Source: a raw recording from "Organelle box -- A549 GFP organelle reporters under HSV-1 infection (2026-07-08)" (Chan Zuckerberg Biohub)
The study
Live A549 human lung adenocarcinoma cells, each well carrying one GFP-tagged organelle marker, are filmed uninfected or after adding mCherry-tagged herpes simplex virus 1 (HSV-1) at MOI 3. The collection allows organelles to be compared with and without infection. For this marker there are 32 fields with virus (wells B4, C4) and 18 uninfected fields (A4, D4); fields of one well may overlap and are not independent replicates.

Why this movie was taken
It is one virus-treated field, well B4, not chosen for what it shows. Top left: GFP-PEX3, marking peroxisomes (maximum projection, which may not span the whole cell depth). Top right: label-free phase, one plane. Bottom left: viral mCherry, which fills infected cells, one plane. Bottom right: Hoechst (DNA), one plane. Spinning-disk confocal, 0.351 µm per pixel; 7 frames, at 0, 3, 6, 9, 12, 15 and 18 h after virus was added. Contrast is fixed, fluorescence is shown at gamma 0.7 and reduced in size, and the brightest parts can saturate. Bleaching, drift and focus are uncorrected. Cells can move, divide or detach unseen between frames.

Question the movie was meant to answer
Do the peroxisome signal, cell shape, nuclei and viral mCherry signal change over 18 h after virus is added, and if so, how and when?

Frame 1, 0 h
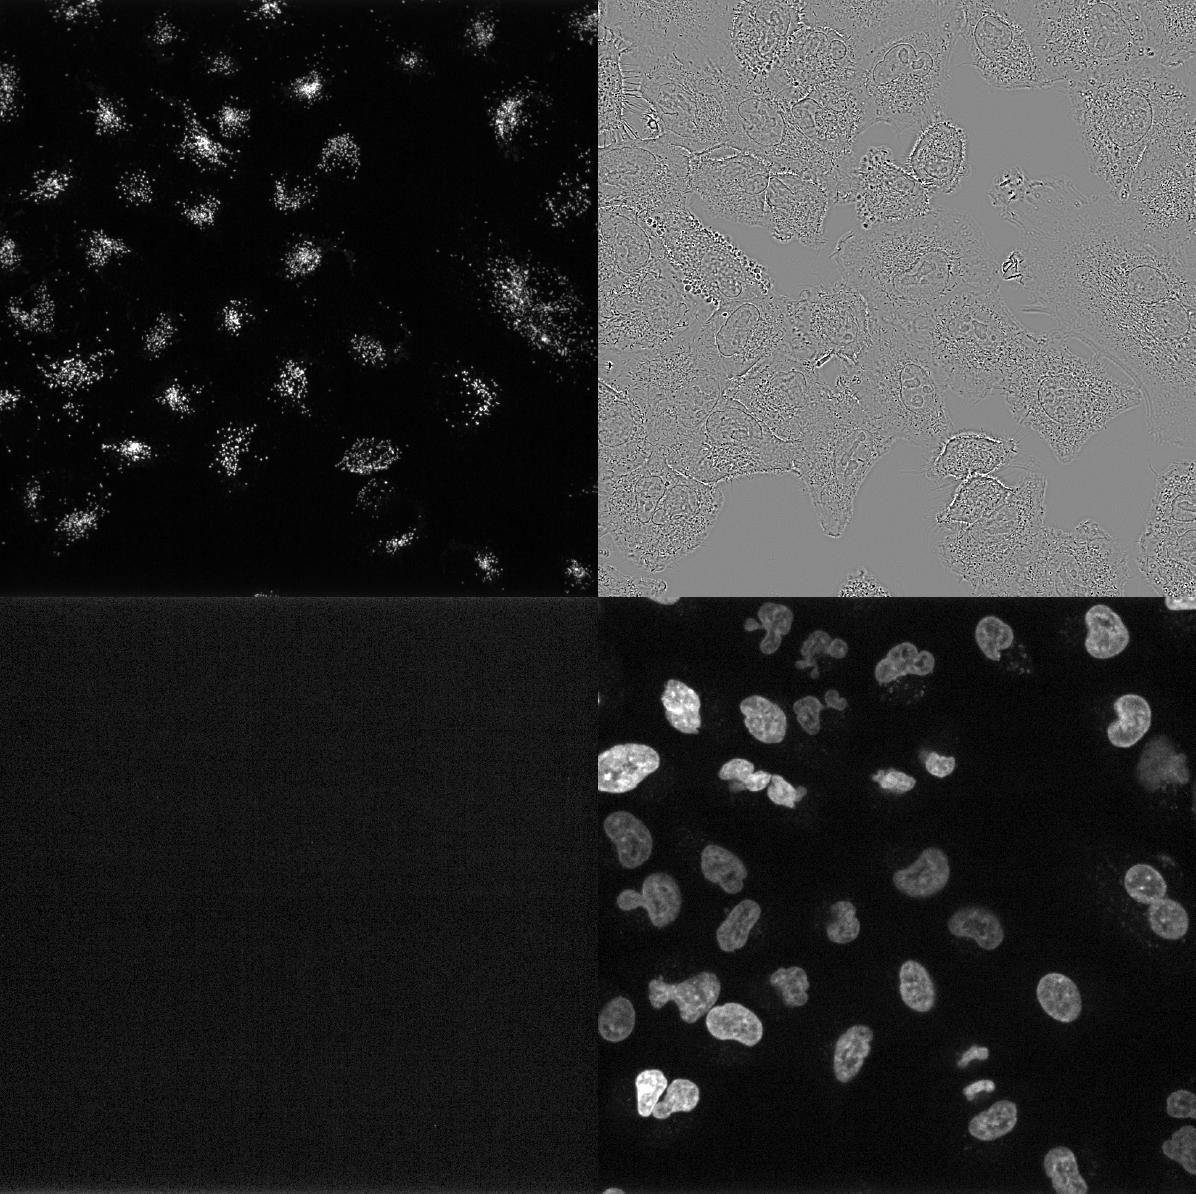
A549 lung epithelial cells are growing here as a loose, flat sheet, and GFP-PEX3 marks their peroxisomes. PEX3 sits in the peroxisome membrane and helps insert other membrane proteins. These organelles oxidise fatty acids, handle hydrogen peroxide, begin ether-lipid synthesis and carry some of the antiviral adaptor MAVS. HSV-1 delivers its genome to the nucleus, where it is transcribed and replicated; other work reports that herpesviruses can increase peroxisome numbers and use their lipids for envelopes. The experiment asks whether infection alters peroxisome abundance or placement as the host cell is taken over.

At 0 h the cells hold no detectable viral mCherry, as expected before viral genes have been expressed, so this is effectively the starting state. Their peroxisomes are separate puncta, mostly gathered beside or over the nucleus, probably around the microtubule-organising centre; one large, apparently binucleate cell spreads them more widely. The cells are well attached, with granular cytoplasm. One is finishing mitosis: two compact parallel chromatin plates lie in adjoining rounded daughters, each with its own peroxisomes, so the population is still cycling. Many other nuclei are lobed or budded and vary in Hoechst brightness, irregularities that predate any viral effect and must not later be attributed to infection.

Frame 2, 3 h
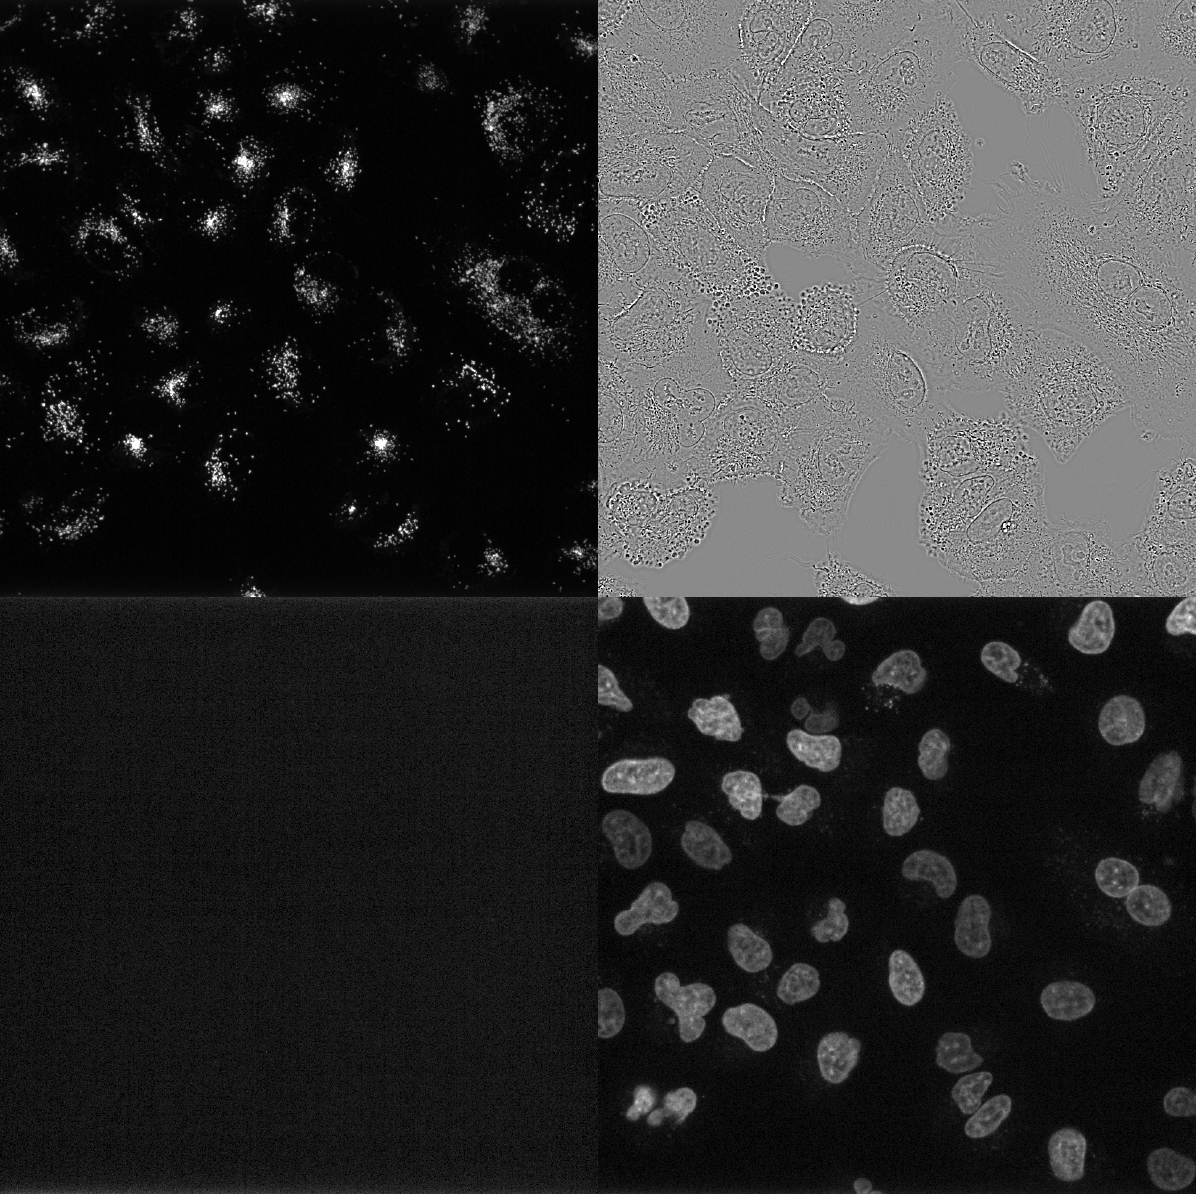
The cells are still behaving like a growing epithelial culture, with no visible sign that the virus has taken over. Viral mCherry remains at background, which cannot exclude entry or early transcription, because reporter protein needs time to accumulate.

The dividing cell has completed mitosis. Its two chromatin plates have decondensed into interphase nuclei, and the daughters have flattened. Peroxisomes scattered through the upper daughter now form a tight cluster beside its nucleus, probably drawn by dynein along a microtubule array rebuilt around the centrosome. Two compact neighbouring cells have also spread and their nuclei enlarged, suggesting they too were newly divided. Another nuclear pair is joined by a thin Hoechst-positive strand, probably a chromatin bridge from faulty segregation.

Elsewhere peroxisomes remain separate puncta, with cell-to-cell differences in clustering but no consistent change. A few cells have become coarsely vesicular, including one with shrunken-looking, blurred paired nuclei; stress is possible, but nothing links it to infection.

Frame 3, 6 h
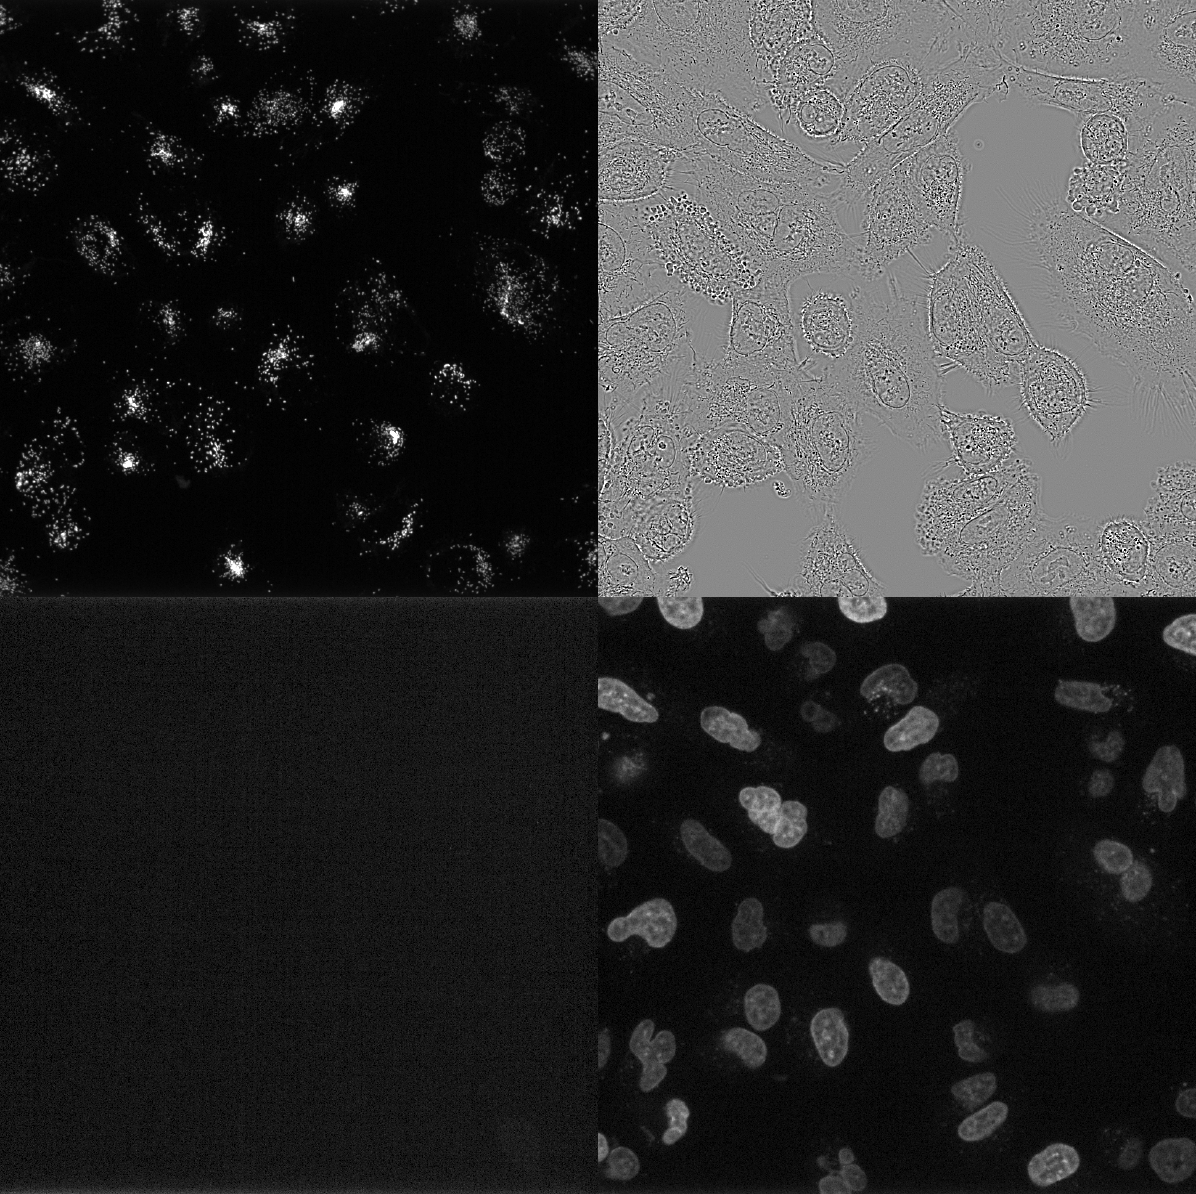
Several cells are now pulling in their margins and rounding, so the sheet is beginning to loosen. The large binucleate cell and a compact neighbour have left fine retraction fibres on the substrate, probably because actomyosin contraction is outpacing adhesion. Two uninfected fields keep spreading and close their gaps over the same hours, so an early HSV-1 cytopathic effect is likely; alphaherpesviruses are known to subvert the host cytoskeleton [PMC5850386]. Viral mCherry has only just become detectable, faintly, in one lower-sheet cell. The retracting cells remain at background, so stress or ordinary motility is still possible for any one of them.

Peroxisomes remain separate puncta, and the field's GFP-PEX3 signal is only about 11% below 3 h. In the binucleate cell they have drawn in from a broad spread to a more compact field, probably following the shrinking cytoplasm.

One large single-nucleated cell near that cell has been replaced by two small touching rounded bodies, one of them blebbing, each with a small nucleus and scattered peroxisomes. An unseen division would fit, but so would constriction of one cell with a split nucleus. The bridged nuclei now abut, and the strand is no longer visible. Many nuclei look dimmer; uninfected nuclei also fade, though less, so bleaching contributes, and rounding out of the focal plane may add to it without DNA loss.

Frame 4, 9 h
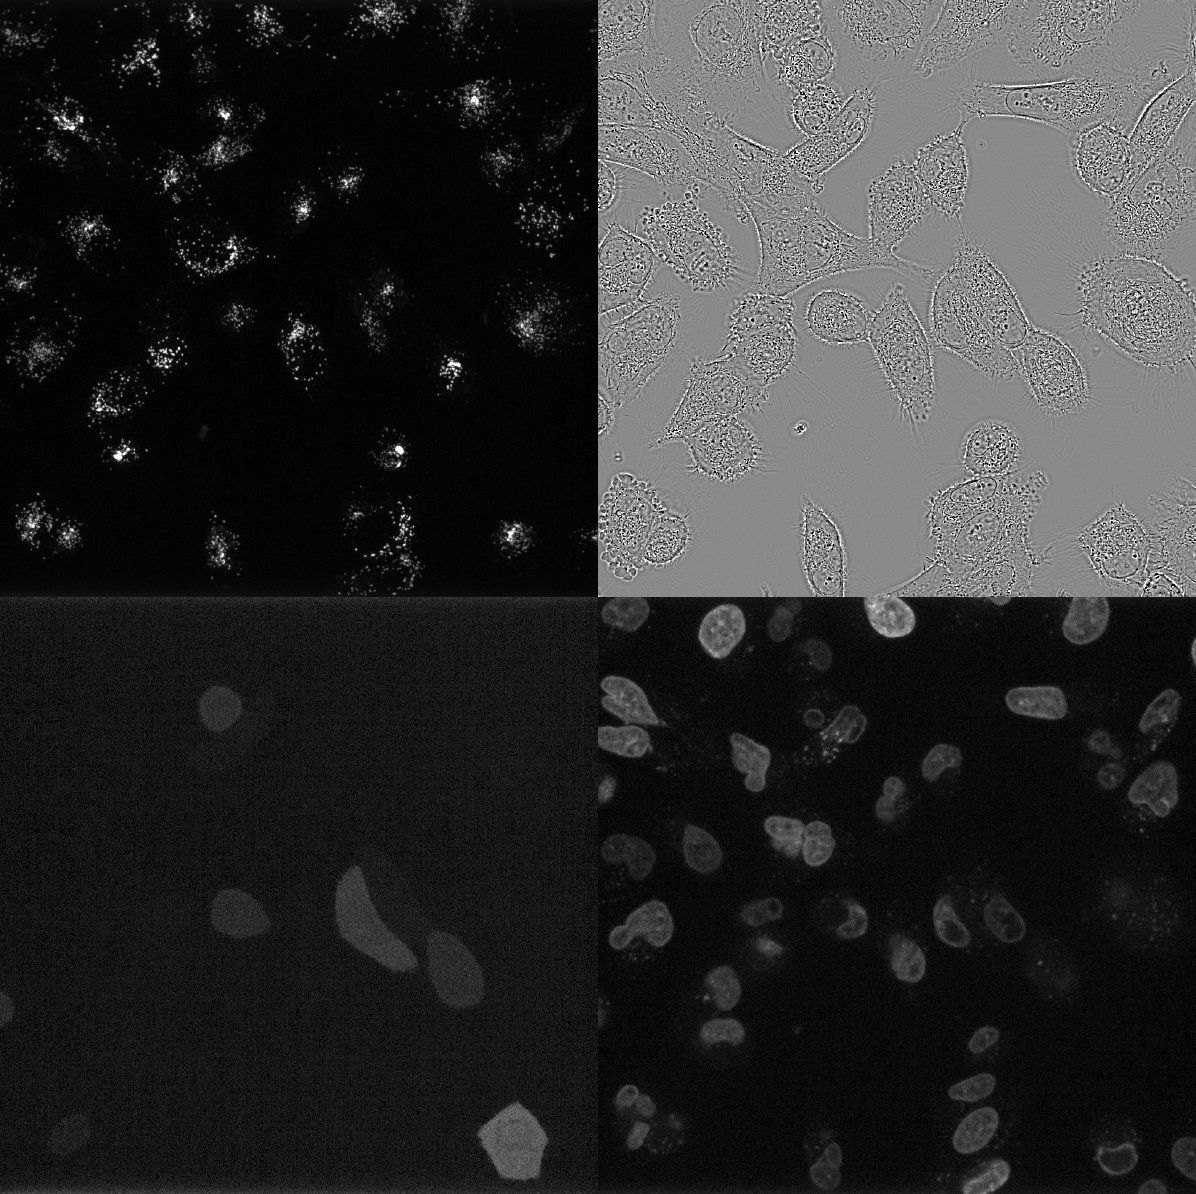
HSV-1 infection is now plainly visible: about nine cells, still a minority, have accumulated viral mCherry at different levels, some only faintly. The single cell that was faint at 6 h has brightened more than tenfold and leads the field. Adjoining cells can differ sharply, probably reflecting different viral doses or start times.

The virus also appears to be reorganising the host nucleus. Several mCherry-positive cells now have Hoechst-poor interiors bordered by rings or crescents of DNA stain; two adjoining nuclei acquired these voids since 6 h. In other work, enlarging HSV-1 replication compartments displace host chromatin to the nuclear edge over about 6–11.5 h [PMC6832731], the likely explanation here.

The compact cell with retraction fibres at 6 h is now mCherry-positive, supporting an early viral effect there. Its peroxisomes have gathered from scattered puncta into a tight cluster, but others show no uniform response. The large binucleate cell has rounded further without clear mCherry, so shape loss is not specific to detectable infection; its nuclei have probably left the focal plane. Beside it, the two small rounded bodies now share one outline holding two nuclei, so any division there did not leave two clearly separate cells.

Across the field the GFP-PEX3 signal is about a quarter below 3 h. Uninfected fields lose none, so bleaching alone does not explain it, but peroxisomes stacked above the imaged depth in rounding cells could.

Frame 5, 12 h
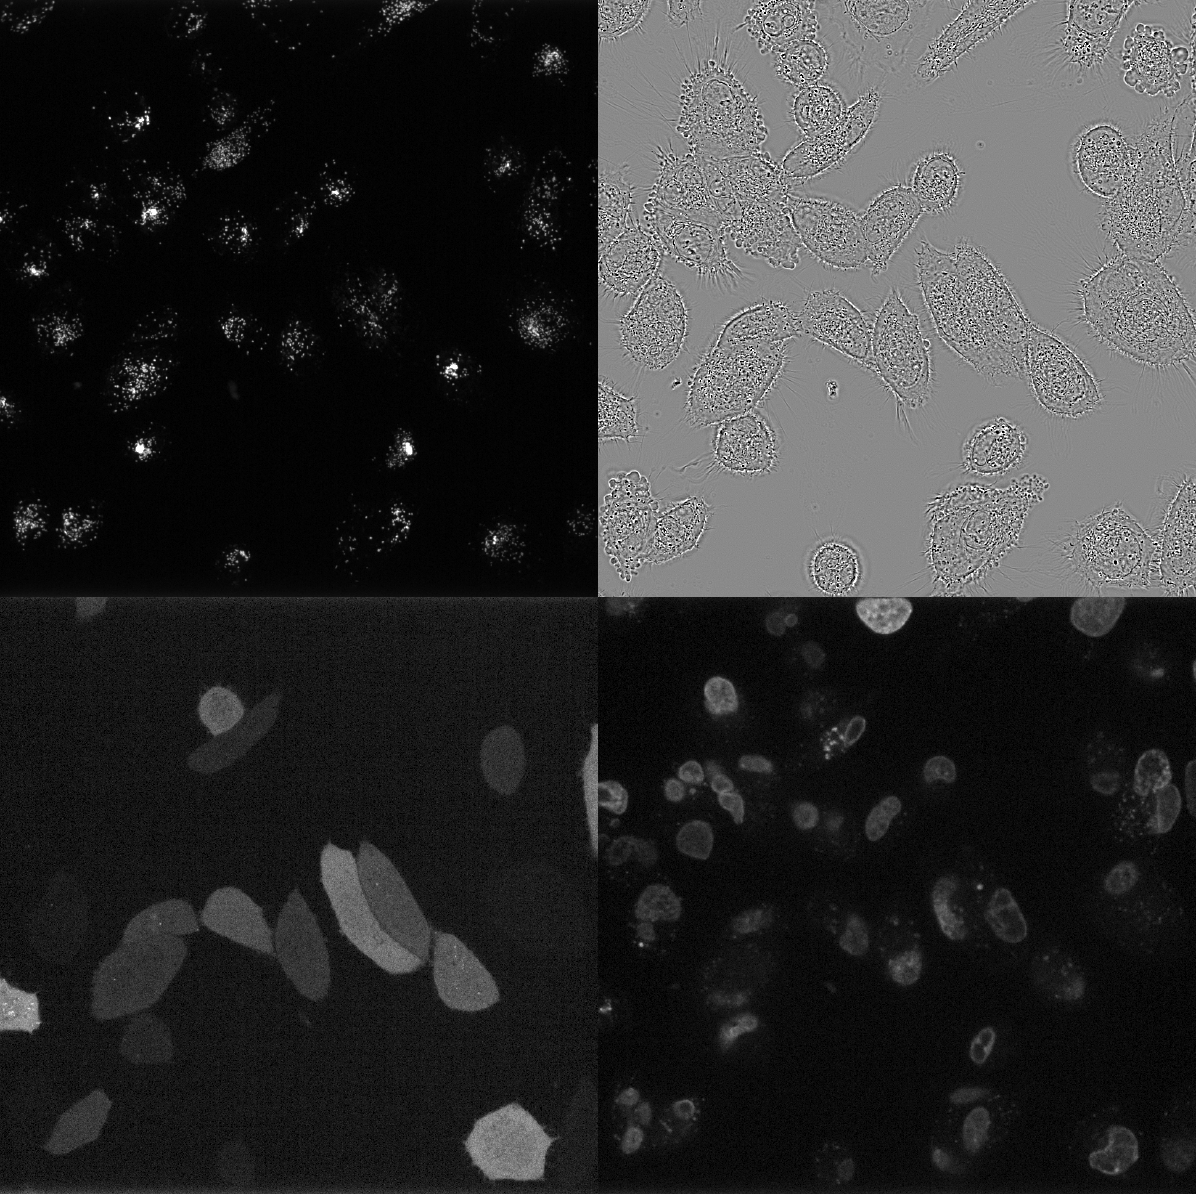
Infection is now in a much broader phase of viral protein production, with mCherry covering about a third of the cell area. Cells positive at 9 h have brightened, and several neighbours have become positive, including most of a chain of touching cells. Because cell-to-cell spread is possible but later expression from the original inoculum fits equally well, the order alone cannot separate them.

The spread cells of the upper sheet have pulled in and left retraction fibres, consistent with weakening adhesion. The rounded binucleate cell has only just begun to show mCherry, while other rounded cells have none, so rounding still does not track the reporter exactly.

The peroxisome signal has dropped: field-wide GFP-PEX3 is about half its 3 h level, with roughly half as many resolved puncta, while two uninfected fields keep theirs. The loss is uneven. The rounded binucleate cell has lost about two thirds, whereas the brightest infected cell shows no net loss since 6 h, so rounding beyond the imaged depth may account for part of it and reduced GFP-PEX3 synthesis for some. In that brightest cell peroxisomes loosen from a compact cluster into a wider field, and in the adjoining infected pair they also disperse, perhaps because viral ICP0 can dismantle microtubules [PMC2882321]. The formerly scattered compact cell keeps its tight cluster. One infected spindle cell shows hazier GFP-PEX3, which may be defocus.

More nuclei look dim or hollow, but one hollowed nucleus lacks mCherry, so chromatin displacement may precede detectable reporter, or have another cause.

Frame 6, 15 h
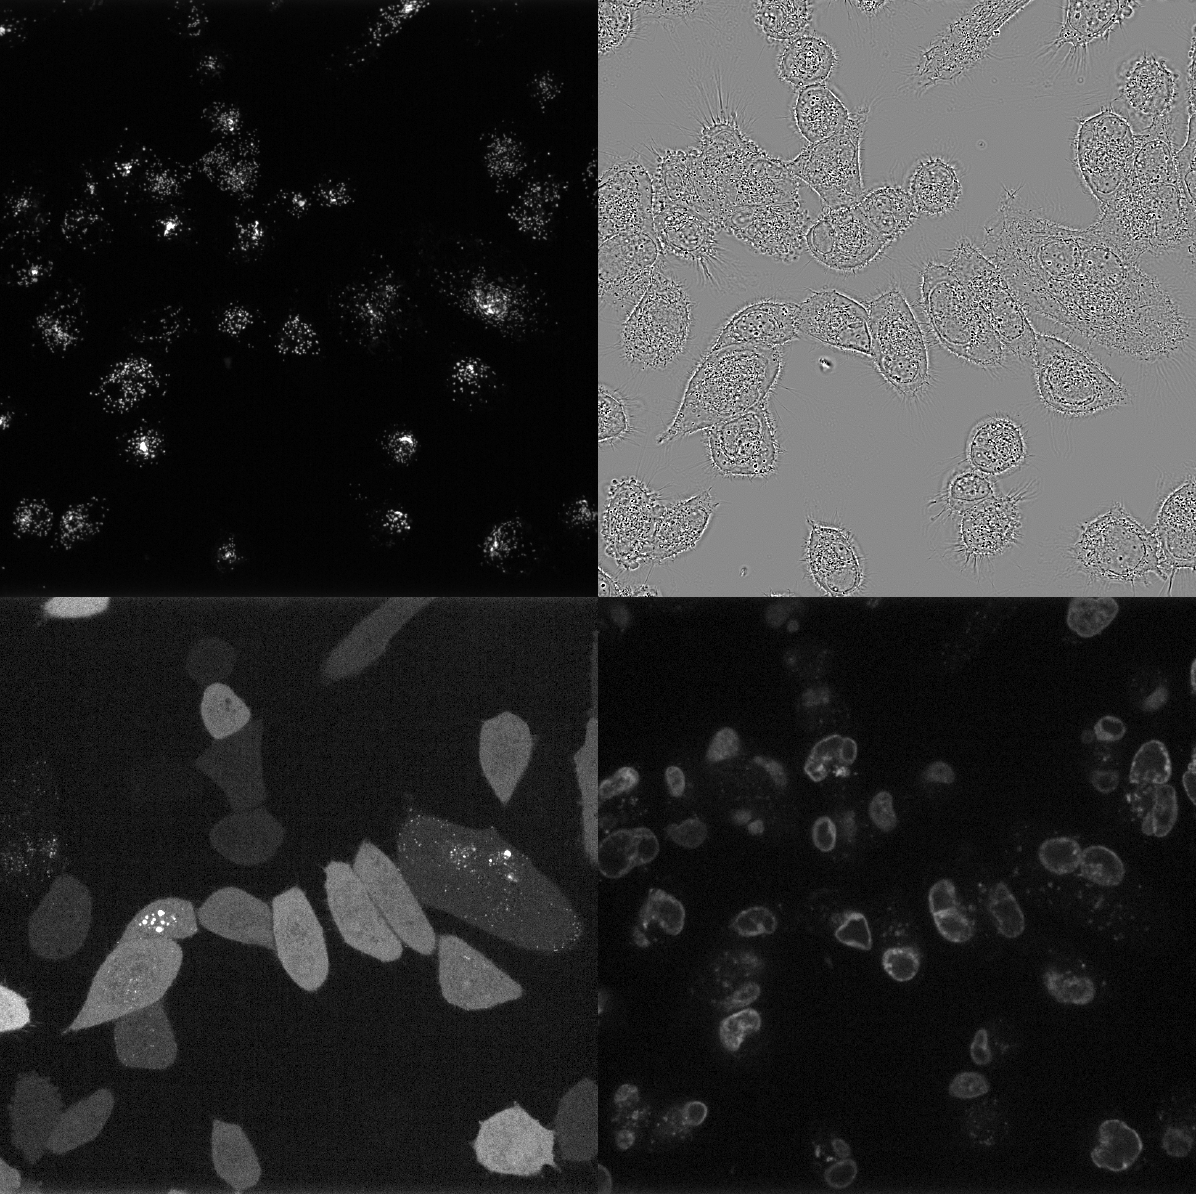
Infection now reaches rather more than half of the cells: the touching chain has largely brightened, and a long spindle cell at the upper edge, a rounded cell near it and others have become positive. The bright member of the adjoining pair rises only slightly while its partner catches up, so reporter output may be levelling off there.

Rounding is not a one-way step toward death. The large binucleate cell, faintly positive while rounded, has respread and brightened, bringing its two nuclei back into focus. Its GFP-PEX3 signal roughly doubles as it flattens, a sign that part of the earlier peroxisome loss was cell height rather than organelle destruction. In the lower sheet, an mCherry-negative area of cytoplasm has retracted sharply into two small rounded bodies.

Bright mCherry bodies have formed in the binucleate cell and one chain cell, possibly reporter held in lysosomes, or protein aggregates. Cells at the left edge also carry many mCherry puncta with little diffuse signal, so at least some reporter may have been taken up rather than made there.

More nuclei show Hoechst-rich rims around poor interiors, consistent with expanding replication compartments; nuclei in two uninfected fields stay evenly filled, though sharper focus contributes here. Field-wide GFP-PEX3 holds at about half its early level. Peroxisomes loosen in several positive cells, including one compact at 12 h, while the negative cell with a hollow nucleus keeps its dense cluster. The former spindle cell's peroxisomes are clearly punctate, so its earlier haze was probably defocus.

